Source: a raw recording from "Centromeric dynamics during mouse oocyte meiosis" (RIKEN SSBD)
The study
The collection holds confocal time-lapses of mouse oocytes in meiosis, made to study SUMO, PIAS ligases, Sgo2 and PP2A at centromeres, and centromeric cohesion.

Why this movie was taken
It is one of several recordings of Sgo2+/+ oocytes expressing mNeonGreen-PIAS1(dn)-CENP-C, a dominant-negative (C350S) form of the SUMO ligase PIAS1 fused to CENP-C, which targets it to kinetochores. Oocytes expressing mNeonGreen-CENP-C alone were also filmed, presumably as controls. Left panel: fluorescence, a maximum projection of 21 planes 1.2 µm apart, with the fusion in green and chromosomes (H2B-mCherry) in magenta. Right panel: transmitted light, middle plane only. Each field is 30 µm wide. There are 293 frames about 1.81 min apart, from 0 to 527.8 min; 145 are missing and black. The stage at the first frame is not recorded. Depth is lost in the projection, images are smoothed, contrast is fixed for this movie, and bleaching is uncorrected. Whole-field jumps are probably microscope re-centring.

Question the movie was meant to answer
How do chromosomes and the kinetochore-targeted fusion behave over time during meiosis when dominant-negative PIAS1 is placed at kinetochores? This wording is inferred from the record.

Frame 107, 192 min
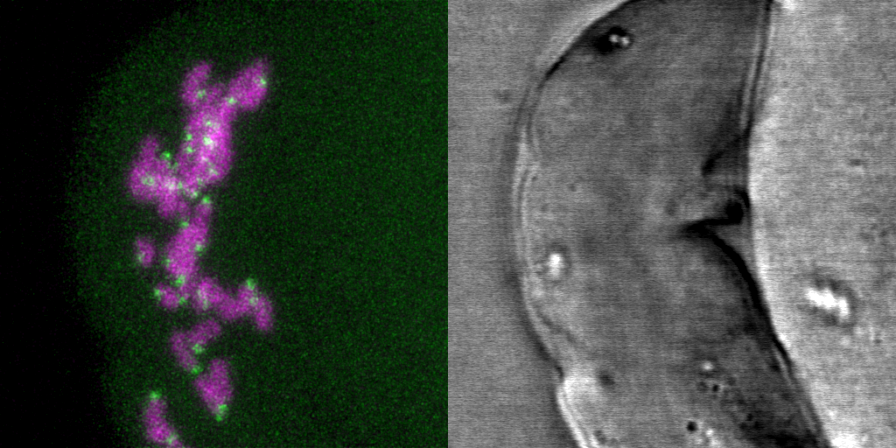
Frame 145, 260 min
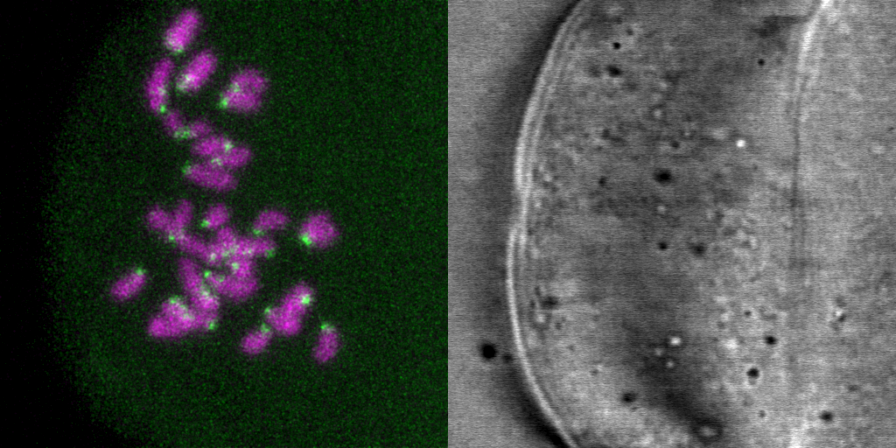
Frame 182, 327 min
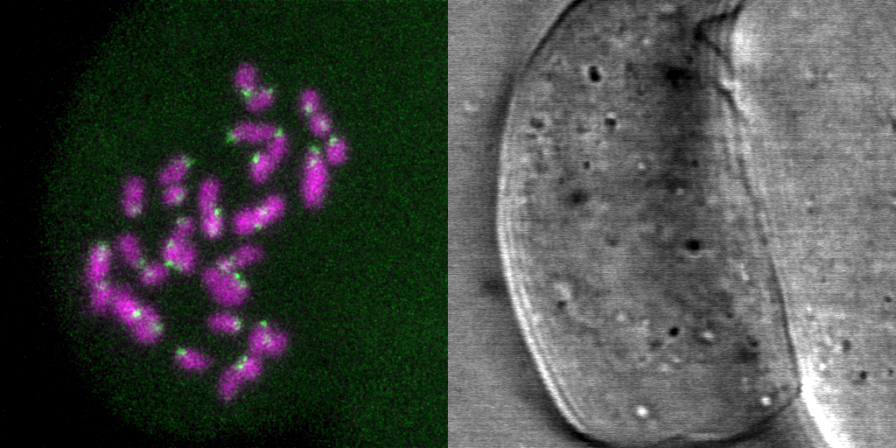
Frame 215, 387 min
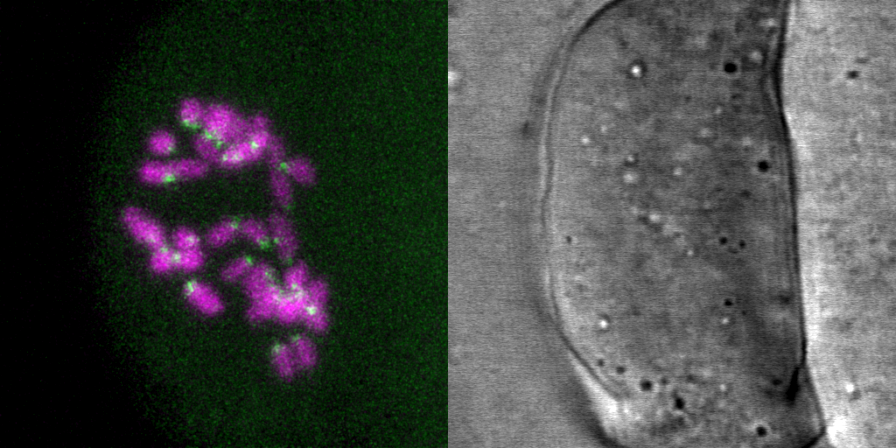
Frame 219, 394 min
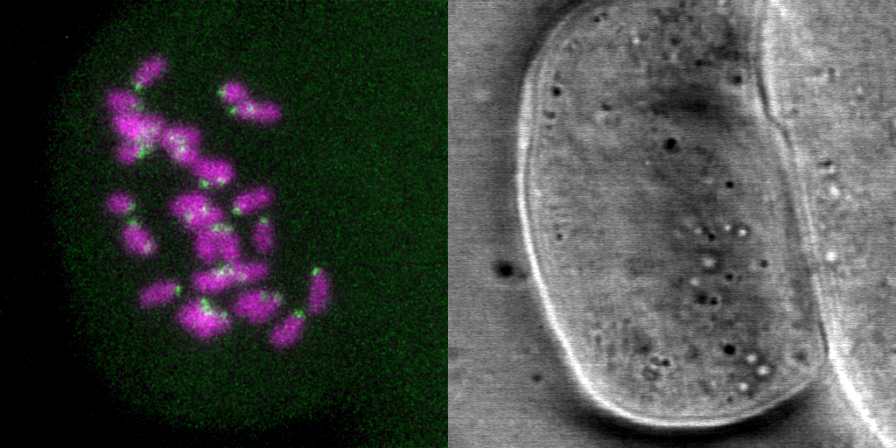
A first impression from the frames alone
Chromosomes repeatedly gather and disperse for hours without forming a plate. Seen: the condensed set is compact near 260, 287, 360, 390, 412 and 486 min and spread near 192, 282, 327, 378, 421 and 479 min, over about 13-18 versus 20-28 µm. Intervals between gatherings are irregular, very roughly 20-75 min. Centromeric ends point inward in some gathered states (260, 318 min). Known: a normal metaphase II spindle holds a stable plate. Inference: microtubule asters that repeatedly form and fail, pulses of contraction, or both. The background does not explain recurrence. The set is probably in the polar body, so an effect of the mutant is not shown.

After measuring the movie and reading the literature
Probable polar-body chromosomes rearrange; no plate seen
In one mouse egg carrying a blocked SUMO enzyme at its centromeres, the chromosomes in what is probably a large first polar body spread out and drew together irregularly for over five hours with no line-up seen, but whether the blocked enzyme matters is untested because no control polar body was filmed that late.

First, what could not be tested: 3D spread (only a projection), microtubules and actin (unlabelled), and control polar bodies after anaphase (0 available). So the motion is seen; its cause and any effect of the mutant are not.

This is one lobe in one cell. After anaphase I at about 70-80 min a daughter set forms a clump (Rg about 3.8 µm, 92-136 min) and from about 192 min is scattered. A much larger cell indents the lobe, so it is probably a large first polar body; frames 47-51 are missing, so its identity is inferred.

The chromosomes do rearrange strongly. In 80 late frames not cut by the edge, Rg spans 4.61-8.57 µm, with step changes several times those of 2 of 2 metaphase I plates. Threshold changes and kinetochore spots give the same curve. No plate appears in 44 of 44 late frames inspected. But 260 and 318 min are not compact, intervals depend on the criterion, and random fluctuation with 6-8 min memory fits (p = 0.13-0.80), although a weak feature near 102 min is not excluded. Centromeres show no inward bias by a crude, unvalidated measure. 'Irregular fluctuation' stands; 'repeated cycles' does not.

Could projection produce it? Partly. H2B area and brightness fall in compact frames, as rotation or overlap would give. Reshuffling within minutes and nearly constant spot numbers argue against rigid rotation alone. Missing frames and the 30 µm field distort timing and extremes.

Lack of a plate is not special to the lobe: 2 of 2 other fusion cells that pass anaphase lack one in the egg. One-spot bodies half the area of two-spot bodies suggest separated sisters, yet more lobe spots are paired (54%) than in L1 (41%) or L3 (27%), which speaks against fuller separation there. SUMO/PIAS is reported to preserve pericentromeric cohesin after anaphase I (cited in PMC12436617), and the nearest paper I opened, PMC9858517, shows microtubule-dependent chromatid scattering after Rec8 loss. Scattering is therefore expected.

Left over is the place and the speed: Rg changes about twice as fast as in 1 of 1 comparable egg set (L1), a comparison biased by clipping. L1 also gathered and re-spread, more slowly. Lobe shape tests conflict: extent correlates (0.36, 0 of 70 shifts as large) but reverses when the lobe fits the field, and other tests are null except roughness in 19 frames. Unstable microtubules, deformation, stress and ordinary polar-body behaviour all remain open. A modest new case of a known phenomenon.

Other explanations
Drivers 2-5 overlap, so percentages are not exclusive.
1. Rotation of a rigid set in projection: about 10% as sole cause, possible contributor. For: Rg range could come from a rod about 27 µm long; H2B area and brightness fall when compact. Against: rings, clusters and chains reshuffle within minutes (412-421 min); spot count barely falls when compact (33.5 vs 35.5; rho 0.17, p=0.13). The decisive 3D test cannot be run.
2. Asters repeatedly forming and failing (first reader): about 15%. Against: no inward centromeres, no significant period; both tests limited, no tubulin.
3. Lobe contraction or flow carrying chromosomes: about 30%. For: visible constriction; lobe extent correlates with Rg (rho 0.36, p=0.0009; 0 of 70 shifted controls as large); contour roughness rho 0.57, p=0.011 in 19 frames with the lobe inside the field. Against: most extents touch the field border, and in the same 19 frames extent reverses (-0.28, p=0.24); roughness is null in all frames (-0.03) and unclipped frames (-0.03); edge radius 0.24 does not beat shifts (p=0.13); step changes 0.10 and 0.16 (p=0.42, 0.20) (all).
4. Ordinary first-polar-body behaviour unrelated to the mutant: about 35% for the motion. Control ends at anaphase; untested.
5. Stress, phototoxicity or degeneration: about 15%. Chromosomes stay condensed and labelled to 528 min, which does not exclude stress.
6. Imaging artefact: jumps do not change Rg and edge-cut frames were removed; gaps and clipping do distort timing and extremes.

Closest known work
Nearest opened: PMC9858517, mouse metaphase II eggs with Rec8 degraded. Same: separated chromatids scatter over hours, some return to the equator, in a microtubule-dependent way restrained by actin, with scatter volume measured in 3D. What is left as new: the place (a probable first polar body), whole-set irregular spreading and gathering, and a PIAS1(dn) background, in one cell.
PMC12436617 (opened): cites Ding 2018; single chromatids with constitutively active separase; passages read do not cover polar-body motion.
PMC8629431 (opened): single chromatids after meiosis I when centromeric Rec8 is lost; passages read do not describe this motion.
PMC3149067 (abstract only): cohesion fatigue scatters chromosomes in extended metaphase in mitotic cells.
PMC3179692 (abstract only): actomyosin and spindle forces in polar body extrusion.

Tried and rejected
Regular cycling: not significant. Centromeres inward: no signal, no positive control. Lobe shape driving spread: mixed results, inconclusive. Chromatid number from total spots: not decisive. Short-lag comparison with L3: too few pairs. Could not be run: 3D Rg, tubulin or actin imaging, post-anaphase controls (the control ends at anaphase; other listed control files have 3 frames), reading the source paper.

